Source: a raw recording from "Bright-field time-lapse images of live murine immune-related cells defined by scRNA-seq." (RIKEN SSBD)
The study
The depositors filmed single live mouse cells in bright field, then isolated each with an automated cell picker and profiled it by single-cell RNA sequencing, which gave the cell its type. One set covers three cell lines (T cell, leukemia, hematopoietic progenitor); the other covers primary blood CD4+ T, CD8+ T and B cells.

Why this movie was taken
It is one of many recordings in a collection pairing label-free images with sequencing-defined cell types; it was not chosen for any event and may be uneventful. It shows one cell typed as the T cell line, apparently imaged in a mixture of the three lines (inferred from the file name). Greyscale transmitted light, Nikon Ti2-E, 20x objective, one focal plane; brightness is optical contrast and depends on focus, not a reporter. 30 frames, 1 min apart, 0 to 29 min. Field 32 x 32 µm, enlarged 4x (0.08 µm per pixel as shown; original 0.32 µm), fixed contrast, no averaging. The crop appears re-centred on the cell each frame, so travel across the dish cannot be read. No treatment or control is recorded; medium, temperature and substrate are unknown.

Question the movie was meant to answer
What do the outline, surface and internal texture of a live cell of this type look like in bright field, and do they change over 29 min?

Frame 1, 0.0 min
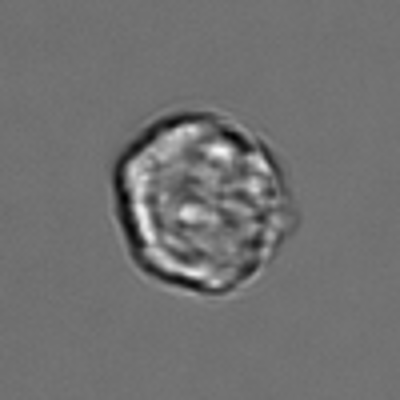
This is a single living mouse cell from a T cell line, later typed by its own RNA. Such lines are proliferating lymphoid cells. In lymphocytes generally, a large nucleus fills most of the cell, and a thin cytoplasmic shell holds mitochondria, vesicles and the centrosome. Beneath the membrane, an actin-myosin cortex sets the shape: its tension rounds the cell, while local actin assembly or cortical weakening lets the surface ruffle, extend or bleb. The recording asks how stable that shape and internal texture are over 29 min without any recorded stimulus.

The cell now looks intact and largely rounded, about 14 µm across, larger than a typical resting blood lymphocyte and in keeping with a growing line. Its outline has gentle corners rather than being a perfect sphere, so cortical tension or adhesion is probably uneven around it. One side has a smooth, strongly refracting margin; the opposite side is thinner and irregular, with a faint small projection that could be a ruffle, a thin lamella or a bleb. This hints at front-rear polarity, but one frame cannot show movement, and tilt or focus could contribute. The interior is mottled by refractile structures, probably organelles and nuclear texture, with no clear nuclear boundary and no sign of division or death.

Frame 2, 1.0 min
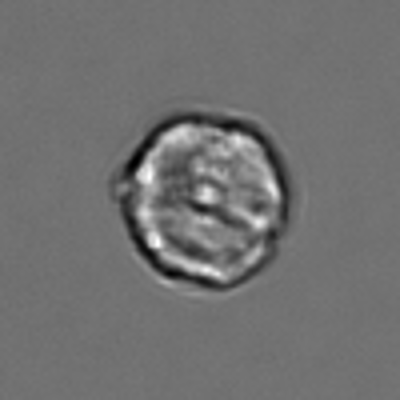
The T cell's surface is being remodelled within a minute while its overall size and rounded form hold, which suggests local, short-lived cortical activity rather than spreading or directed crawling. The thin, irregular margin has become a mostly smooth, sharply refracting edge, apart from a shallow notch, and its faint projection is gone. On the opposite side, which was smooth before, a small knob about 1 µm wide now protrudes. In lymphocytes, actin-driven ruffles or microvilli and small pressure-driven blebs can all turn over this fast, and these images cannot tell them apart. This weakens my earlier hint of front-rear polarity.

The interior has also rearranged: a bright central body remains or has been replaced by a similar one, and a dark oblique line now runs from beside it toward the notch. This could be a fold in the nucleus or a boundary between nucleus and cytoplasm. A loosely attached cell rolling or shifting in focus could explain part of both changes.

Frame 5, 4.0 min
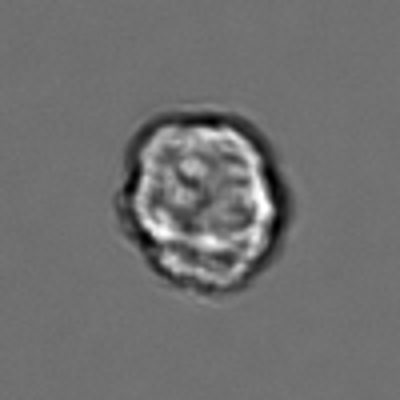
The T cell is building a modest internal and cortical asymmetry while its surface keeps churning. A thin skirt, probably a lamella or ruffle, appears along one flank at 2 min and is much less distinct by 4 min. The neighbouring margin, about a quarter-turn away, becomes ragged at 3 min. By 4 min a bright transverse band there sets off a cap about 3 µm deep, and the cell is slightly longer than wide. The cap may be organelle-rich cytoplasm beside the nucleus, a local bulge, or an overlapping membrane fold. The flank that bore the small knob now carries a broader, faint flap, so protrusion there has continued or recurred.

The round refractile body can be followed throughout, so it is probably one structure, perhaps a nucleolus or a vesicle. It shifts about 2 µm away from the cap side, mostly between 2 and 3 min, which suggests that the contents moved or the cell rolled. The oblique line vanished by 2 min, which argues against a stable nuclear fold.

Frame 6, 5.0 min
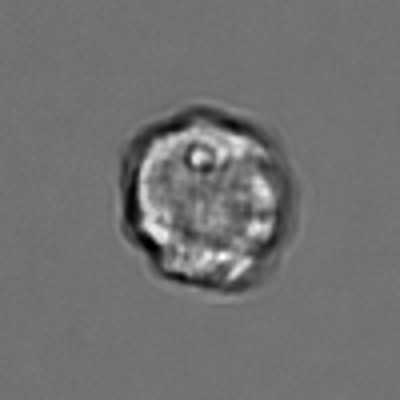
The T cell keeps its cap for another minute while the surface around it is remodelled, so the asymmetry outlasts individual protrusions. The transverse band has broken into bright grains and short streaks that fill the cap, and a shallow indentation marks one end of its boundary. This favours organelle-rich cytoplasm beside the nucleus over a single membrane fold. The smoother, finely mottled region next to it, about 8 µm across, is probably the nucleus, although no envelope is resolved.

The refractile body is now a sharp, bright core with a dark rim, about 1 µm farther from the cap and near the edge of this region. A vesicle or lipid droplet now seems likelier than a nucleolus, but a focus change could also sharpen it and smooth the texture.

Faint, thin skirts border both flanks, and the far margin has gained a blunt corner. Actin-driven ruffling could explain this, but with no lasting elongation, crawling is not evident.

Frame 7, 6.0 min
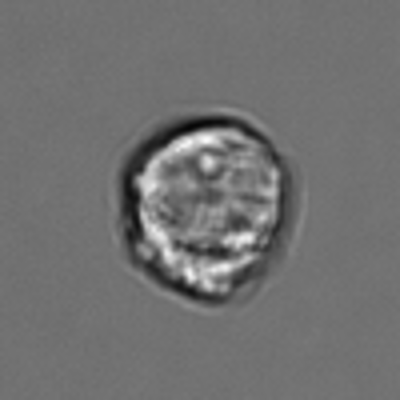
The T cell keeps its polarized contents while its cortex goes on remodelling, so the cap now looks like a sustained feature and the surface shapes like transient ones. A dark, curved boundary divides the granular cap, still about 3-4 µm deep, from the rest of the cell. This fits organelle-rich cytoplasm lying against one side of the nucleus, although a membrane fold or a groove in the cell surface could look the same.

At the cap's edge, the indentation has filled out and a rounded knob about 1 µm wide sits there, probably a small bleb or the tip of a ruffle. The blunt corner on the far margin has relaxed into a smooth arc, as cortical tension would produce, while a faint skirt persists along one flank.

The refractile body has barely moved, but its dark rim has faded. The presumed nuclear region is also more coarsely streaked, so focus or slight rolling probably contributes, and its nuclear identity remains tentative.

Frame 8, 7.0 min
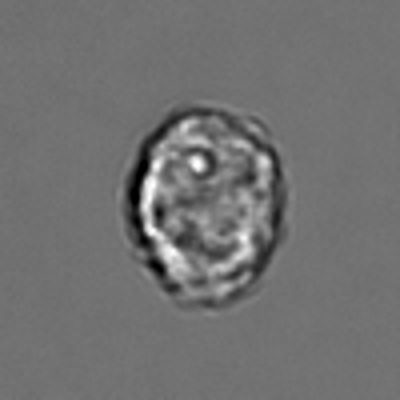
The T cell has become more oval along the axis from the cap to the opposite margin, now about 16 by 12.5 µm. A modest cortical push at the far end, or squeezing of the flanks by actomyosin, could produce this, although a loosely attached cell turning or tilting would look similar. The far margin now bulges slightly beyond the refractile body, leaving a mottled strip of probable cytoplasm there. A small flap, either a ruffle or a low bleb, sits on its shoulder.

The broad skirt along one flank has largely withdrawn and the knob beside the cap has flattened, so these protrusions last only a minute or so.

The cap's sharp dark boundary has broken into short curved streaks, so I overstated it as a sustained feature: some asymmetry remains, but the compartment is less distinct. The refractile body has regained its dark rim almost in place, which fits a persistent vesicle or droplet passing in and out of focus. One minute of elongation does not establish crawling.

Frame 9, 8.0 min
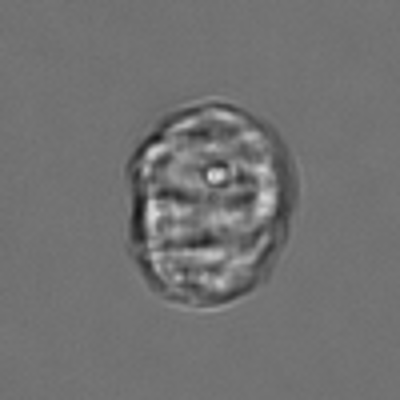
The T cell holds its oval form, about 16.5 by 13.5 µm, for a second minute while its contents shift, so the elongation was more than a one-frame fluctuation. The refractile body has moved nearly 2 µm, toward one flank and back toward the cap, reversing its earlier drift. Cytoplasmic flow or motor-driven transport could carry a vesicle or droplet that far in a minute. However, the texture throughout the cell changed too, and the strongly refracting flank lost contrast, so slight rolling or a focus change is at least as likely.

The cap is again marked off, about 4 µm deep, by a straight bright band with grains beyond it. Its fading at 7 min was therefore probably optical or brief. A second, dark band now crosses mid-cell, which makes folds or focus effects plausible for both bands and leaves the nuclear boundary unresolved.

The shoulder flap is gone, leaving a smooth far margin, while a faint skirt has widened along one flank. Protrusions still turn over without a lasting leading edge.

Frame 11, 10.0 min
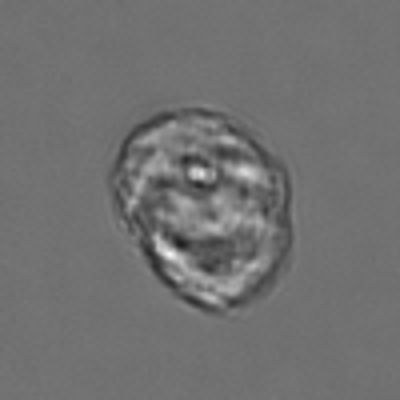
The T cell changes from an even oval to a tapered one while staying about 16.5 µm long, so its cortex is probably pulling in unevenly rather than the cell extending. By 9 min the cap end has narrowed to a blunt point with a smooth, strongly refracting rim, while the opposite pole is briefly ragged. By 10 min that pole is smooth and broad, the flank leading to the narrow end has straightened, and the long axis has tilted. Actomyosin tension concentrated near the cap could do this, but tilting of a loosely held cell would also shift the bright rim and the axis.

The cap's straight band and grains have given way to a dark zone inside the rim. I therefore gave the cap too much weight as a discrete organelle-rich compartment. The refractile body dims at 9 min and brightens again with little displacement, consistent with a focus change.

Thin, frilled flaps now edge both flanks, probably ruffles. The narrow end might be an early rear, but one tapered shape does not establish migration.

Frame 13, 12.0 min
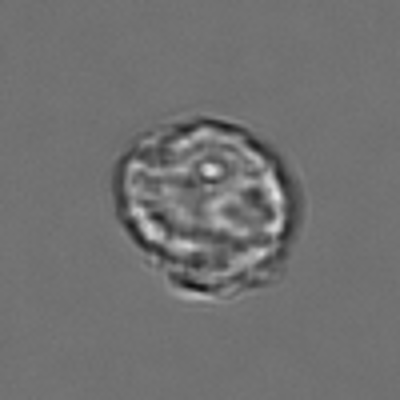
The T cell has lost its taper and drawn up into a compact, nearly round body, so the narrow end was a short-lived shape and I no longer favour it as an early migratory rear. At 11 min that end broadens into a pale lobe with a slight shoulder on one flank. By 12 min the main body is about 14 by 13 µm, and a thin, sharply refracting flap, roughly 1.5 µm deep, is left along its former tip. Cortical contraction could have pulled the thick cell body back, leaving a ruffle or slack membrane fold; a collapsing bleb is also possible.

The smaller outline and strong rim around most of the cell suggest it became rounder and taller, although an oval cell tipping upright would look the same.

The refractile body stays within about 1 µm of its place in the crop. Its irregular bright core becomes one round spot with faint rings, which fits a focus change around one vesicle or droplet.

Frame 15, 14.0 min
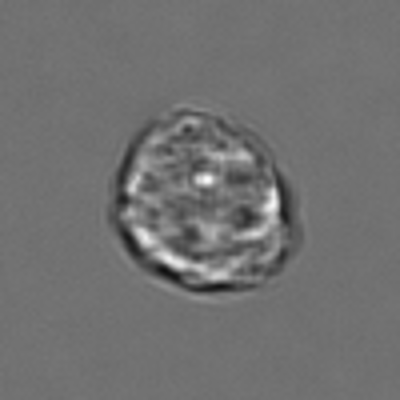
The T cell takes most of its former flap back into the main outline, which argues against a collapsing bleb. By 13 min the flap has become a smooth crescent nearly 2 µm deep, still set off from the body by dark patches. By 14 min most of that boundary is gone, and mottled cytoplasm reaches a strongly refracting margin. Cytoplasm probably flowed into a pocket of weakly supported membrane, as in a broad, low bleb whose cortex then re-forms, although a ruffle folding back or a slight roll would look similar. A bright arc still sets off a small lobe at one end of this margin, so the merger is incomplete.

The opposite pole rises into a low, thin-rimmed dome by 14 min, a small notch marks the flank beside the lobe, and a faint skirt edges the other. The cell is mildly oval, about 15 by 13 µm, with its long axis turned roughly 50° from its direction at 8 min. The refractile body, however, holds almost the same place relative to the cell as then, so the turn was probably reshaping rather than the whole cell rotating flat. Local protrusion therefore continues without a lasting polarity.

The refractile body breaks into several bright spots at 13 min and is compact again at 14 min, shifted less than 1 µm toward the former flap. A small vesicle cluster is possible, but refocusing is simpler.

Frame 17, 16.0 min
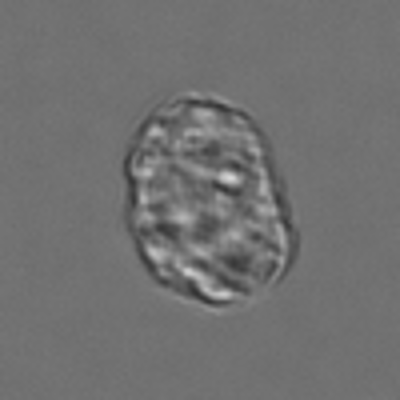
The T cell pushes its domed pole into a broad lobe, then lengthens into an oval, probably because cortical contraction drives cytoplasm into a weaker or actively extending part of its surface. By 15 min the dome is about 4 µm deep and spans nearly the whole cell, with shallow waists where it joins the body. By 16 min the waists have mostly smoothed out, leaving one small notch, and the cell is about 17 by 13 µm. Its projected area is nearly unchanged, so it has redistributed its contents rather than spread. The brief waist was too shallow and transient to suggest cytokinesis.

Granules on one side of the lobe at 15 min and mottling throughout by 16 min suggest that cytoplasm filled it, as in a maturing bleb or broad pseudopod. The strong rim also faded, so a flatter shape, tilt or refocusing may contribute.

The refractile body moves about 2 µm toward one flank and passes through a ringed appearance, again fitting a vesicle or droplet changing focus. Elongation has recurred, but crawling remains unproven.

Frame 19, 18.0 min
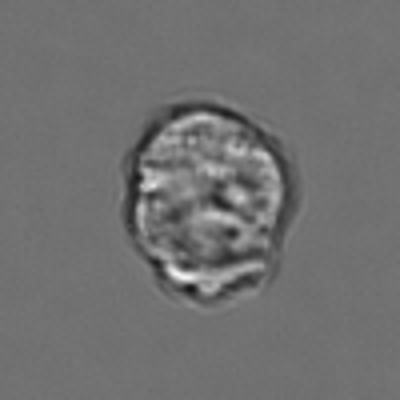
The T cell draws most of its contents into a rounder body and leaves a shallow pocket at one pole, so the main body rounds up although the whole outline stays oval. Shape has again eased back from an elongated phase, as expected if cortical actomyosin tension rises and relaxes without fixing a front or rear.

The sequence is uneven. At 17 min one flank swells into a ragged, granular bulge while its other end becomes angular, and a thin crescent appears at the adjacent pole. By 18 min the bulge is gone, the main body is about 13 µm across, and a bright curved line separates it from a crescent 2-3 µm deep. With the crescent included, the cell is still about 15.5 by 13 µm. The granules suggest that cytoplasm entered the flank bulge. The crescent could be a broad bleb lying outside the older cortex, or a ruffle left as the body withdrew.

The rim has sharpened, which would suit a taller cell, but tilt or refocusing could contribute. The refractile body shifts nearly 2 µm toward the crescent and blurs, while a new internal arc near it could be a nuclear fold or displaced organelles.

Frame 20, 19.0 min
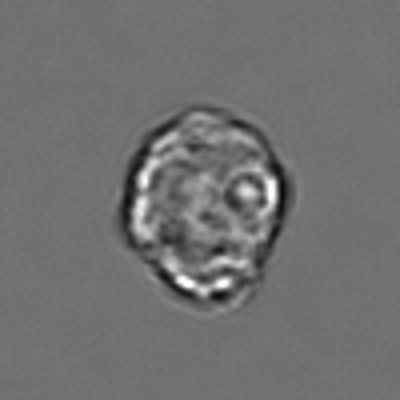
The T cell is taking its polar pocket back into the main body, much as it did with the earlier flap at 12-14 min. The bright line that closed off the crescent has broken up. On one side the strongly refracting margin now follows the outer edge, while on the other a short wavy remnant and a thin flap persist. Cytoplasm probably flowed into the pocket as a new cortex assembled beneath its membrane, as in a maturing bleb, although an unfolding ruffle or slight roll could look the same. Overall size hardly changes, at about 16 by 13 µm, so contents are being redistributed rather than the cell spreading. A low, thin-rimmed dome now rises at the opposite pole.

The refractile body moves less than 1 µm but regains a sharp core and a round dark ring beside one flank, strengthening the case for a spherical vesicle or droplet. The neighbouring arc has vanished, so a stable nuclear fold is unlikely. Smoother central texture may mark the nucleus, but refocusing could also explain it.

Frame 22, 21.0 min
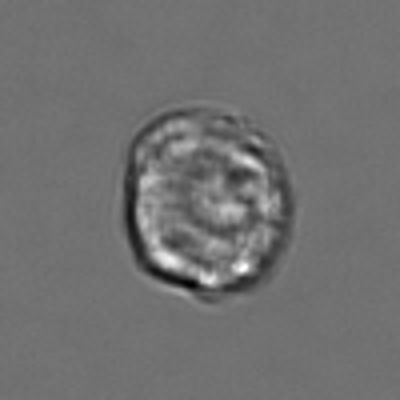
The T cell finishes absorbing its polar pocket, then rounds up again, repeating the cycle in which cytoplasm fills a bulge and cortical tension smooths it away. At 20 min mottled contents fill the former pocket, making a lobe about 8 µm wide with a sharp notch on one flank, while the opposite dome has broadened and gained granules. By 21 min the notch is gone and the body is about 15 by 13 µm, leaving only a flap less than 1 µm deep at the former lobe. The filling supports a maturing bleb over a thin ruffle, although rolling could add to it.

A grainy crescent about 2 µm deep now lies outside a bright arc on the flank beside the dome, perhaps a new bleb or membrane fold. Protrusion has thus shifted around the cell rather than establishing a front.

The refractile body stays in place but loses its ring at 20 min. By 21 min only a diffuse patch lies about 2 µm away, so I can no longer identify it confidently; defocus is likelier than loss.

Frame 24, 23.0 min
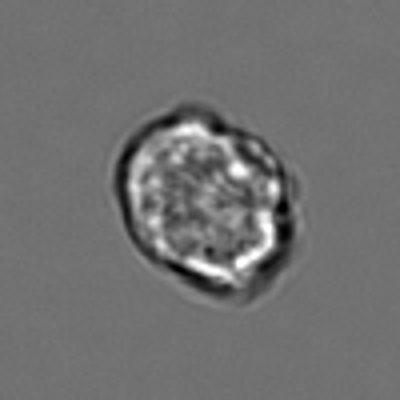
The T cell shifts its protrusive activity to new parts of its surface while its size holds, so the cortex stays active without settling on a front. At 22 min the flank that carried the grainy crescent straightens, and beside it the outline juts into a blunt corner and a small granular lobe. Contents probably flowed toward locally weakened cortex or an actin-driven bulge. By 23 min that corner has been drawn in, leaving a thin flap outside a bright, angular inner margin. A low knob about 3 µm wide now rises at the domed pole, and a narrow pocket containing bright grains lies beside it. New blebs or folded ruffles could explain both.

The strong rim now encircles almost the whole cell and the interior is finely mottled. A tauter, taller body would look like this, but the outline is no smaller or rounder than at 22 min, about 16 by 13 µm, so refocusing is the simpler reading and tightening is not shown. A compact bright spot near the pocket may be the refractile body returning to focus, but without its dark ring I cannot confirm its identity.

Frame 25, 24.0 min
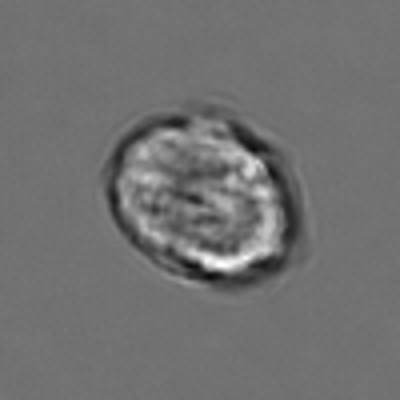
The T cell smooths most of its surface into an even oval, absorbing the small pocket beside the domed pole and rounding off the angular margin opposite. Renewed cortical tension could flatten both. Because mottled contents now reach the rim where the pocket was, cytoplasm may have filled it, favouring a bleb that re-formed its cortex over a folded ruffle. The knob at the domed pole has lost its distinct outline. There the strong rim is interrupted by a grainy patch about 3 µm wide with a faint veil beyond it, so this stretch of surface is probably still being remodelled. Thin skirts also edge both flanks.

The cell is still about 16 by 13 µm, but its long axis has turned, so contents were redistributed or the cell rolled. Fine mottling has become coarse streaks with a short dark slit near the centre, and the rim has softened. This could be a nuclear fold, but refocusing is simpler. The compact bright spot has become a dimmer, irregular patch about 1 µm nearer the margin, leaving its identity as the refractile body unconfirmed.

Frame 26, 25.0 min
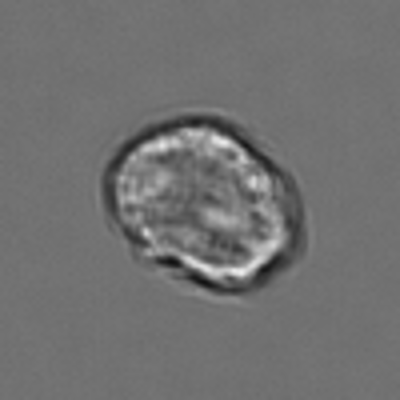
The T cell finishes repairing the disturbed surface at its domed pole while its cortex pulls in elsewhere, so remodelling has moved around the cell again. The grainy gap in the rim and the veil beyond it have given way to a smooth, continuous margin lined with bright granules. This fits a small bleb whose cortex re-formed and was drawn back, although an infolding ruffle would look similar. The margin opposite is now flattened and angular, with a notch about 1 µm deep and a tiny knob at one end, probably where cortical contraction is uneven. The skirt on the other flank has widened to 1-2 µm, as a ruffle or slack membrane might.

Overall size holds near 16 by 13 µm. The central slit and coarse streaks have faded, weakening the nuclear-fold reading. The centre is now smoother, with granules around it, which suggests a nucleus ringed by organelles, but refocusing could produce this pattern. A small bright spot persists near the skirted flank, still not identifiable as the refractile body.

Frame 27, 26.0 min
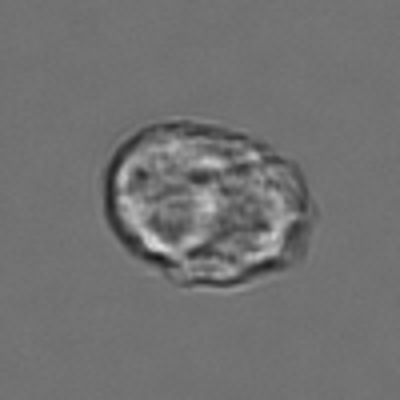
The T cell pushes contents into two weakly supported parts of its surface, so the contracted margin and skirt of the last minute are already being remodelled. The flattened, notched margin now carries a low lobe about 5 µm wide and 2 µm deep, with striped, mottled contents partly set off from the body by dark patches. Beside it, about half of the skirt has filled with granular material out to a new rim, while the rest remains a thin flap. Cytoplasm probably flowed in where the cortex was slack, as in broad blebs, although unfolding ruffles or a slight roll could look similar.

The domed pole has flattened, and its strong granular rim has become faint and streaky. With overall size still about 16 by 13 µm, contents were redistributed, or the cell tilted.

The smooth centre has given way to dark patches, a bright central patch and an oblique line running in from the notch, which weakens the nucleus-ringed-by-organelles reading. The refractile body remains unidentifiable.

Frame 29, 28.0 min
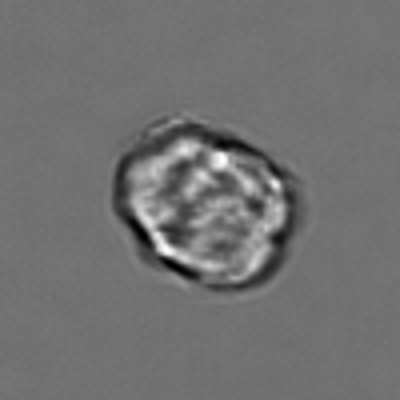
The T cell first shifts its bulge across the cell and then draws its outline in, but it stays oval rather than rounding up. By 27 min the lobe on the flattened margin has merged with the body behind a strongly refracting edge, while a smooth bulge about 7 µm wide and 2 µm deep rises on the opposite flank, bounded by a notch. By 28 min most of that bulge has been drawn in, leaving a thin flap. Contraction at one margin probably drove cytoplasm toward weaker cortex, which then tightened, although rolling could move the bulge too.

The cell's outline covers about 10% less area than a minute earlier, and the cell is now about 15 by 12 µm along an oblique axis, with a strong rim nearly all round. It may therefore have become taller, but its length-to-width ratio has not fallen, and refocusing also changes the rim. A notch about 1 µm deep marks the side that bore the skirt, suggesting uneven tension.

A sharp, round bright spot about 1.5 µm wide appears near the flank that bulged. It resembles the lost refractile body, strengthening defocus over loss, but the gap in tracking leaves its identity unproven. The interior is again coarsely streaked, with no resolvable nucleus.

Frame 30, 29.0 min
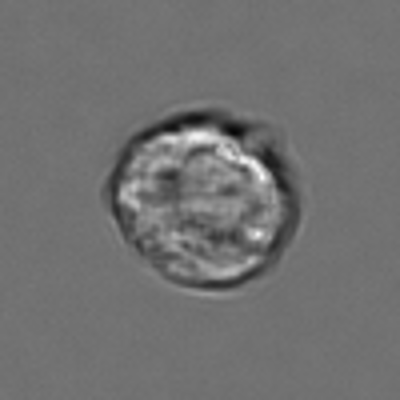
The T cell rounds up in the last minute, so the oval form it held has relaxed while its cortex is still being remodelled. The outline goes from clearly oval to about 14.5 by 13 µm and covers roughly 10% more area, regaining what it lost a minute earlier. The thin flap and the notch have both smoothed out. The straight, strongly refracting margin opposite the flap has relaxed into a thin-rimmed arc lined with streaked, mottled material, and the strong rim now lies on the other side. Cytoplasm probably filled the relaxed side as local tension eased, although a roll would also move the bright rim. Outside the strong rim, a faint knob about 2 µm wide has appeared, either a new bleb or a ruffle.

The round spot seen at 28 min is gone from its place. A smaller one lies about 7 µm away, too far to call the same body without assuming a roll. A dark arc now borders a smoother central region about 7 µm across, possibly the nucleus, but similar patterns have vanished within a minute.

Over 29 min, this cell repeatedly bulged, lengthened and rounded up, with no sustained polarity, division or death visible. Its overall size was far more stable than its surface or texture.

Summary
This living mouse T-line cell probably holds its body together with a contractile actin-myosin cortex. Known biology suggests that tension rounds the cell, while weak cortex or local actin assembly lets the surface bulge or ruffle; neither was labelled here. Over 29 min the cell alternated between rounded and oval forms while its projected area stayed within about 10% of its mean. It was nearly round for the first 6 min (about 14 µm across), about 16 by 12.5 µm at 7 min, compact at 12 min, about 17 by 13 µm at 16 min, and mostly oval until 28 min (15 by 12 µm). It rounded up in the last minute (14.5 by 13 µm). Its long axis swung about 50° by 13 min, back by 20 min, then about 80° by 26 min. The refractile body did not follow the first swing, so that was probably reshaping. Flaps and pockets formed at changing sites, and several merged with the body (12-14, 18-20 and 26-27 min). Narrowing at 9-10 min did not last. The refractile body, probably a vesicle or droplet, was followed until about 20 min. No division, death or lasting front appeared.

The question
The movie answers this partly. The outline is rounded to oval, with a length-to-width ratio of about 1.1 to 1.3, and it changes within a minute. The surface carries transient flaps, lobes and notches. The interior is mottled with granules and streaks, and apart from the refractile body its texture is largely unrecognisable from one minute to the next. One focal plane cannot separate organelle movement from tilting or refocusing: the rim was weaker when the cell was longer and larger in outline, which either flattening or focus could cause. No nucleus is reliably resolved. Two other T-line cells filmed the same way also stayed rounded with shifting bulges (ratio at most about 1.2), whereas one leukemia cell extended strongly (above 2). These few cells cannot define a type, and re-centring hides any migration.

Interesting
1. Pockets that fill and merge suggest blebs whose cortex re-forms. However, blebs in Arp2/3-depleted T cells grow in about 19 s and retract in about 32 s (PMC7028084), so frames a minute apart could join separate events, and pockets lasting 2 min would be unusually slow blebs. Confidence is moderate for merging and low for mechanism. Film membrane, F-actin and myosin reporters every few seconds in three dimensions, with and without myosin inhibition.

2. Bulging moved around the cell without fixing a front, and elongation recurred without a regular rhythm. Suspended fibroblasts show similarly irregular, minute-scale contractions that need myosin (PMC4275901), and human T-lymphoblasts in suspension were mostly spherical before chemokine was added to polarize them (PMC3131241). The cell may lack such a cue. Confidence is moderate for the changing sites and low for the cause. Compare uncoated with ICAM-1-coated surfaces, with and without chemokine, tracking uncropped fields for hours.

3. A refractile body with a core about 1 µm wide, dark-rimmed at 5, 7 and 19 min, persisted about 20 min, moving at most about 2 µm per minute, then became unidentifiable. Another cell of this line kept a larger ringed body, about 4 µm wide, through its recording, so such bodies can be stable. It could be a lipid droplet, lysosome or other vesicle. Confidence is moderate that it was one structure until then, but low for identity or fate. Use neutral-lipid and lysosome dyes with z-stacks.

